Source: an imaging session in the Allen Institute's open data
# Two ways to answer a grating: a 4–5 Hz rhythm and a few deep interneurons in mouse visual cortex

Show this resting mouse the same strong drifting stripes twice, and the inhibitory neurons of its primary visual cortex may give two different answers. On some trials they pulse together, four or five times a second, from layer 1 to the deepest level imaged. The pace of the pulsing follows the stimulus closely, rising by a similar step with each doubling of contrast. On other trials there is no pulsing, and a small group of deep interneurons climbs to a high, sustained level of activity. Many trials fall between these extremes. When the mouse runs, only the second answer appears.

Beneath both answers lies another surprise. Strong gratings make most of these inhibitory cells less active. All of this comes from one hour in one animal, and the mechanisms offered below are proposals that the recording did not test.

## The circuit and the experiment

Cortical inhibition is shared among several families of cells. Parvalbumin (PV) cells inhibit the cell bodies of excitatory neurons. Somatostatin (SST) cells inhibit dendrites and also many other interneurons. VIP cells chiefly inhibit SST cells, and further types populate layer 1, just under the surface. Earlier work showed that VIP cells favour faint gratings and SST cells strong ones (Millman et al., 2020), and that running changes how these families respond (Dipoppa et al., 2018).

Here the fast calcium indicator jGCaMP8s was targeted to all inhibitory neurons of a five-month-old male mouse. A two-photon microscope followed 511 cell bodies in eight stacked planes, each 400 µm wide, from 30 to 321 µm deep. That spans layer 1, layers 2/3 and probably the border of layer 4. The families carried no separate labels, so any family name given to a cell below is a guess. Activity is expressed as ΔF/F, the fractional change in a cell's fluorescence. The neuropil, the mesh of inhibitory axons and dendrites between the cell bodies, supplied a pooled signal.

The mouse had no task and was free to run on a disc. It saw 1,094 gratings, each drifting for two seconds in one of eight directions and followed by a second of grey. Two blocks varied contrast from 5% to 80% at a drift rate of one cycle per second (1 Hz). Two others varied drift rate from 1 to 15 Hz at 80% contrast. Six minutes of grey screen divided the session. The mouse was still on 793 trials and ran on 83, all of the latter in the contrast blocks.

Grating onsets are placed 20 seconds after their logged times, where the responses show them to be. The contrast and drift rate of each trial were inferred from an ordered condition code, a reading supported by the graded responses.

## The grating sets the pace of an internal rhythm

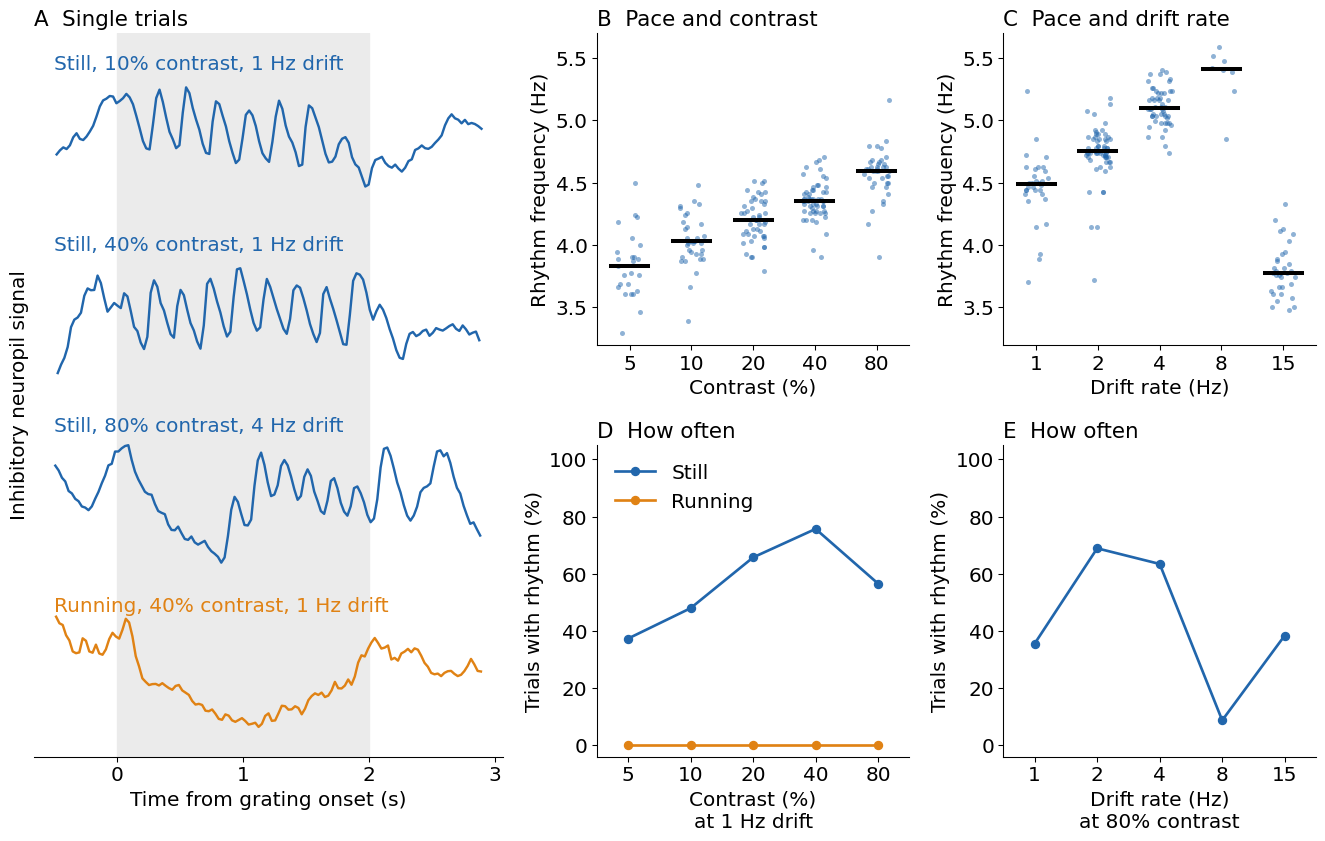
In the still mouse, the inhibitory network broke into a rhythm on 57% of the trials in the contrast blocks, most often at 40% contrast (panel D), and on about 43% in the drift-rate blocks. A trial counts as rhythmic when its oscillation exceeded that of 99% of grey-screen periods. Panel A shows clear examples, with the grating period shaded. Each plane was imaged only 9.5 times a second, but pairs of planes were visited in turn, so together they resolve individual cycles. When a grating was omitted, the rhythm appeared on only 2 of 19 occasions.

The rhythm sped up with contrast (panel B, one dot per trial). Its median frequency was 3.83, 4.04, 4.20, 4.35 and 4.59 Hz at 5, 10, 20, 40 and 80% contrast, or about 0.18 Hz per doubling. Both contrast blocks, half an hour apart, showed this progression. It was regular enough that the frequency on one rhythmic trial identified the contrast about half the time in a held-out block, against about one time in five by chance.

Faster drift raised the frequency further, from 4.5 Hz at the slowest drift to 4.8, 5.1 and 5.4 Hz at drift rates of 2, 4 and 8 Hz (panel C). The cells were therefore not simply following the stripes: a grating drifting at 4 Hz produced a rhythm at 5.1 Hz. At 8 Hz drift the rhythm nearly vanished, appearing on only eight trials (9%, panel E). At 15 Hz it returned on 38% of trials, but at only 3.8 Hz, the pace of the faintest grating.

Visually evoked rhythms of 3–5 Hz are known in mouse visual cortex, where they reduce neurons' responsiveness (Einstein et al., 2017). They have been tied to the loop between cortex and thalamus (Nestvogel and McCormick, 2022). Voltage imaging has found similar waves in PV and SST cells, mainly after a grating ends (Haziza et al., 2025). This mouse showed such after-waves too. On 44% of still trials with slow, 80% gratings, a few slower waves near 3.4 Hz followed the return to grey.

One plausible mechanism is that thalamic cells alternate between a burst and a silent pause, and that stronger visual drive ends each pause sooner. On that view, 15 Hz stripes act as a weak input. Alternatively, the rhythm may lock to every fourth stripe, which would give 3.75 Hz. Familiar stimuli are also known to promote such rhythms (Kissinger et al., 2018), but one session cannot show whether experience contributed.

## The beat spans the column, and the deep neuropil leads

Of the 511 interneurons, 460 (90%) fluctuated in time with the rhythm. Stray light from the pulsing neuropil could inflate that count, but 324 cells (63%) kept the beat when the entire neuropil signal was subtracted. The locked cells moved almost in unison: 98% peaked within an eighth of a cycle of the population (87% after that subtraction), and hardly any took the opposite phase. Brain movement would be expected to brighten some cells while dimming others, so it is an unlikely cause. The rhythm's dependence on contrast also argues against breathing or heartbeat.

In any one cell the beat was small. Its median amplitude was 0.047 ΔF/F in the two deepest planes and 0.018 in the upper 200 µm, or 0.026 and 0.014 with the neuropil fully subtracted. The deep neuropil also peaked first. In three pairs of planes imaged at the same instant and separated by about 130 to 290 µm, the deeper plane led by about 9 ms, and it led on more than nine trials in ten. A pair only 32 µm apart differed by less than a millisecond.

This pattern could reflect a volley that arrives from the thalamus near layer 4 and spreads upward. However, the lead was no larger in the widest pair, where the cell bodies showed almost none. Different interneuron types also handle calcium at different speeds, and a change in the mixture of types with depth could produce a similar lag.

## Strong gratings turn most interneurons down

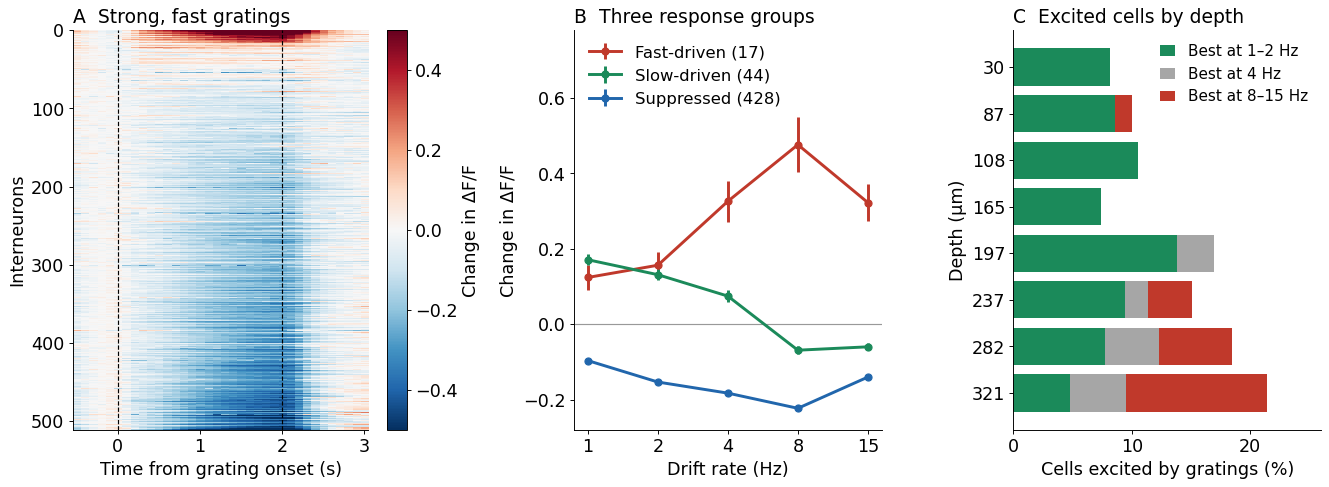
Averaged over the beats, the commonest response was a fall. In the still mouse, high-contrast gratings drifting at 4 or 8 Hz suppressed 439 cells (86%) and excited 37 (7%). These counts compare the grating's last second with the grey just before it. Panel A shows every cell in the second drift-rate block, ordered by its response in the first. All 433 cells suppressed in the first block fell again in the second, and 407 cells remained suppressed when the entire neuropil signal was subtracted. The 428 suppressed cells that no drift rate excited form the "suppressed majority" of the figures.

Suppression reached 94% of cells in layer 1 and 75% in the deepest plane. With 8 Hz drift, fluorescence completed half its fall in about 0.7 seconds and recovered halfway within 0.35 seconds of the grating's end. With slow drift, the number of suppressed cells grew with contrast, from 3 at the lowest contrast through 166, 298 and 340 to 391 at the highest.

One second of grey was too short for full recovery. When a grating was omitted, the population kept climbing, by a further 0.13 ΔF/F. Measured against those blank trials, even the 5% grating held down about 160 cells. For most of these cells, a blank screen was a more active condition than a strong grating.

Strong gratings are known to suppress VIP cells (Millman et al., 2020). But a fall this widespread differs from a survey of molecularly identified interneurons, in which most families were predominantly excited by gratings (Bugeon et al., 2022). Those gratings were finer and lasted only half a second, which may explain part of the difference. Two mechanisms could produce the fall seen here. A few strongly driven interneurons could inhibit the rest. Or the grating could reduce the local excitation on which the rest depend, as in surround suppression, where excitation and inhibition fall together (Ozeki et al., 2009). Fewer active interneurons need not mean that excitatory cells were released from inhibition, and those cells were not recorded.

## The excited minority is sorted by depth

Only 71 cells (14%) were excited by at least one drift rate, and their preferences changed with depth (panels B and C above). Cells preferring slow drift, at 1 or 2 Hz, occurred in every plane, and made up 30 of the 33 excited cells in the upper 200 µm. Of the 17 cells that preferred 8 or 15 Hz, 16 lay at 237 µm or deeper, and ten were in the deepest plane. The preferences were stable: 35 of 36 cells that favoured slow drift in the first block did so in the second, as did 15 of 18 that favoured fast drift.

The 44 slow-driven cells lost their response as the stripes sped up, and on average were mildly suppressed at 8 Hz. Sixteen of them were sharply selective, responding at least three times more to their best orientation than to the perpendicular one. Only two of the 17 fast-driven cells were that selective, although the groups were too small and varied for a firm difference in tuning.

The fast-driven cells had the largest responses, averaging 0.48 ΔF/F at 8 Hz, and their fluorescence kept climbing throughout the grating. They also behaved as a unit. Their trial-to-trial fluctuations correlated at 0.49 with one another, and almost as strongly when they lay more than 150 µm apart. Their correlation with the suppressed majority was zero.

The depth gradient may reflect inputs, with cells near layer 4 receiving fast signals that are filtered out higher up. The deep group's slow build-up and preference for high contrast resemble SST cells, whose excitatory synapses strengthen during sustained firing. But calcium also accumulates during steady firing, and PV cells remain a possibility.

## The deep cells and the rhythm trade places

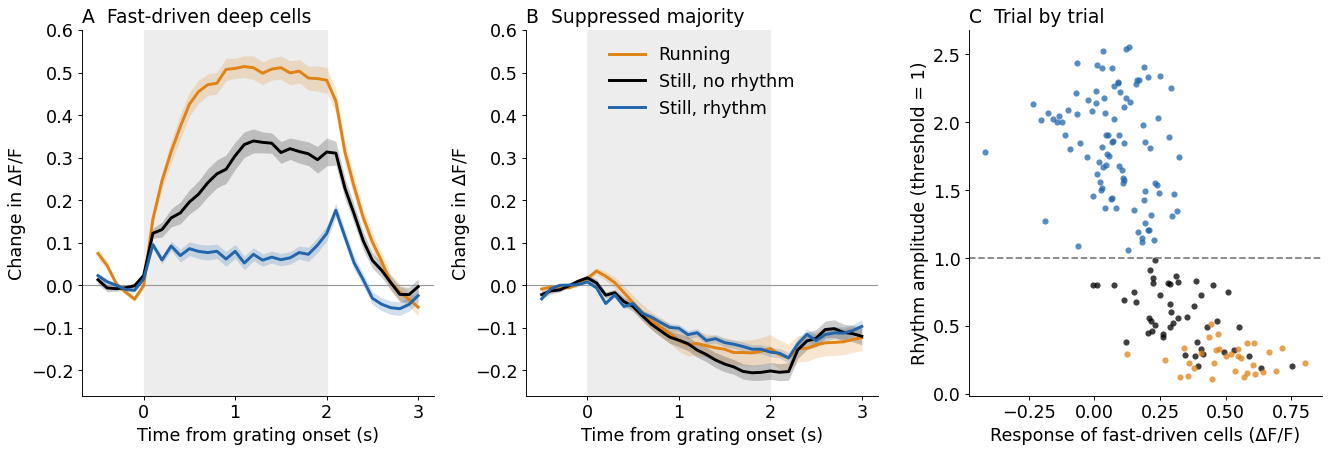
The fast-driven cells were singled out by their drift preference, which held even on trials without a rhythm. Yet their activity closely tracked whether a trial was rhythmic. The figure shows responses to slow gratings of 40% and 80% contrast. In the still mouse, these cells rose by only 0.07 ΔF/F when the rhythm appeared and by 0.32 when it did not. During running they rose by 0.50. With 15 Hz drift the split was wider still: 0.04 with the rhythm and 0.50 without it.

Across all 793 still trials, with the effects of the stimulus removed, the group's activity correlated at −0.72 with the strength of the rhythm. Mismatched trials never gave a value beyond ±0.16. The relation held in fluorescence uncorrected for neuropil (−0.61) and when trials with even slight disc movements were excluded. Sixteen of the 17 cells leaned the same way, as did about 30 other cells, most of them also deep. The suppressed majority showed only a weak relation, of opposite sign (0.14), and the slow-driven cells were somewhat more active on rhythmic trials (0.30).

The deep cells gave no advance warning. Their activity just before the grating was unrelated to the coming rhythm (0.02), and on both kinds of still trial they began with a similar small jump. The two courses parted over the next few tenths of a second. Intermediate trials were common (panel C), perhaps because the network can switch partway through a grating.

The deep cells might prevent the rhythm by damping the synchronous volleys that sustain it. Equally, the rhythm's repeated pauses might deny them the steady excitation they need. A hidden change in arousal could also govern both.

These cells are unlikely to be the sole source of the widespread suppression. With slow gratings, their response varied about sevenfold across the three conditions, while the majority fell by between 0.13 and 0.18 ΔF/F (panel B). They may still contribute. With 15 Hz drift, the majority fell by 0.19 on trials without the rhythm, when the deep cells were active, and by only 0.08 on rhythmic trials.

## Running removes the rhythm, and the effect outlasts the run

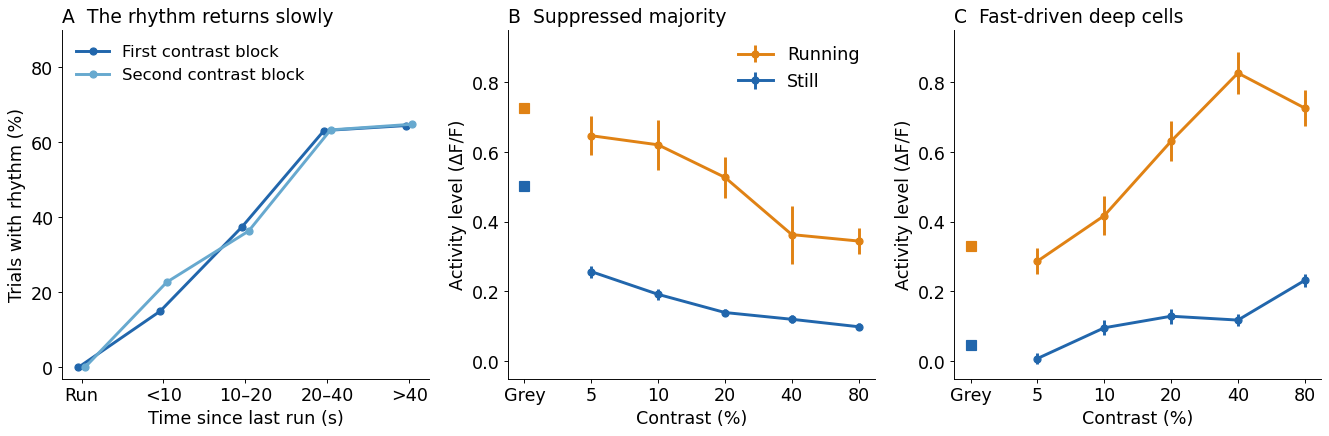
None of the 83 running trials was rhythmic, compared with 201 of 353 still trials in the same blocks. Stopping did not restore the rhythm at once. It appeared on 19% of still trials within 10 seconds of a run, on 37% between 10 and 20 seconds, and on about 64% thereafter. About half of the earliest trials fell in pauses between bouts, but the delay remained without them. The two contrast blocks gave nearly the same recovery (panel A), which argues against a gradual drift in the recording.

So slow a return points to a lingering state of arousal. Acetylcholine or noradrenaline could hold thalamic cells out of their bursting mode for some time after the legs stop. The block was more complete here than in some earlier studies, which found similar rhythms during high arousal (Einstein et al., 2017). This mouse ran in only a few clusters of bouts, so the difference should be treated cautiously.

Running also raised the level of inhibitory activity (panels B and C). During strong, slow gratings, the suppressed majority sat at 0.35 ΔF/F while the mouse ran and at 0.11 while it was still. The deep group sat at 0.76 against 0.17. Higher contrast continued to push the two groups in opposite directions.

During running, faint gratings of 5–10% contrast appeared to excite 337 cells and suppressed none. That resembles the known preference of VIP cells for weak stimuli. Yet on nine of these 30 trials the mouse had only just set off, and the rise was then twice as large. On most of the others the cells were recovering from a stronger grating. The majority reached about 0.63 ΔF/F, short of the 0.73 it showed during the one spell of running before a grey screen. About half of its cells did exceed their own grey-screen level, so some may truly be excited, but the count of 337 probably overstates their number.

## Shared state outweighs the stimulus

For the typical interneuron, the identity of the grating predicted 14% of the variation in activity on held-out trials. Adding the disc's movements raised this to 34%, and adding the mean activity of cells in other planes raised it to 52%. Even small movements marked a change of state. Around twitches of the disc that never became a run, activity rose in 384 cells (75%), starting just before the twitch and peaking about 1.4 seconds after it. No pupil or eye record was available, so these movements are the only outside measure of arousal.

The shared fluctuations weakened little with distance. In the still mouse, cells in the same plane correlated at 0.24 when within 100 µm of each other and at 0.19 when more than 300 µm apart. Cells stacked above one another but separated by more than 150 µm of depth correlated at about 0.18. Subtracting the whole neuropil signal lowered these values by about a quarter and left the pattern intact. A broadly distributed input, such as a neuromodulator or feedback from other areas, would explain this better than connections between neighbours.

Almost no cell stood apart. Only one of the 511 responded to none of the gratings. With the strictest neuropil subtraction there were seven, and these were typically barely brighter than the background. Completely silent cells may have escaped detection. Among the visible ones, a search for excitation alone would have called most of the population unresponsive, when nearly all of it was reporting the grating, usually by becoming quieter.

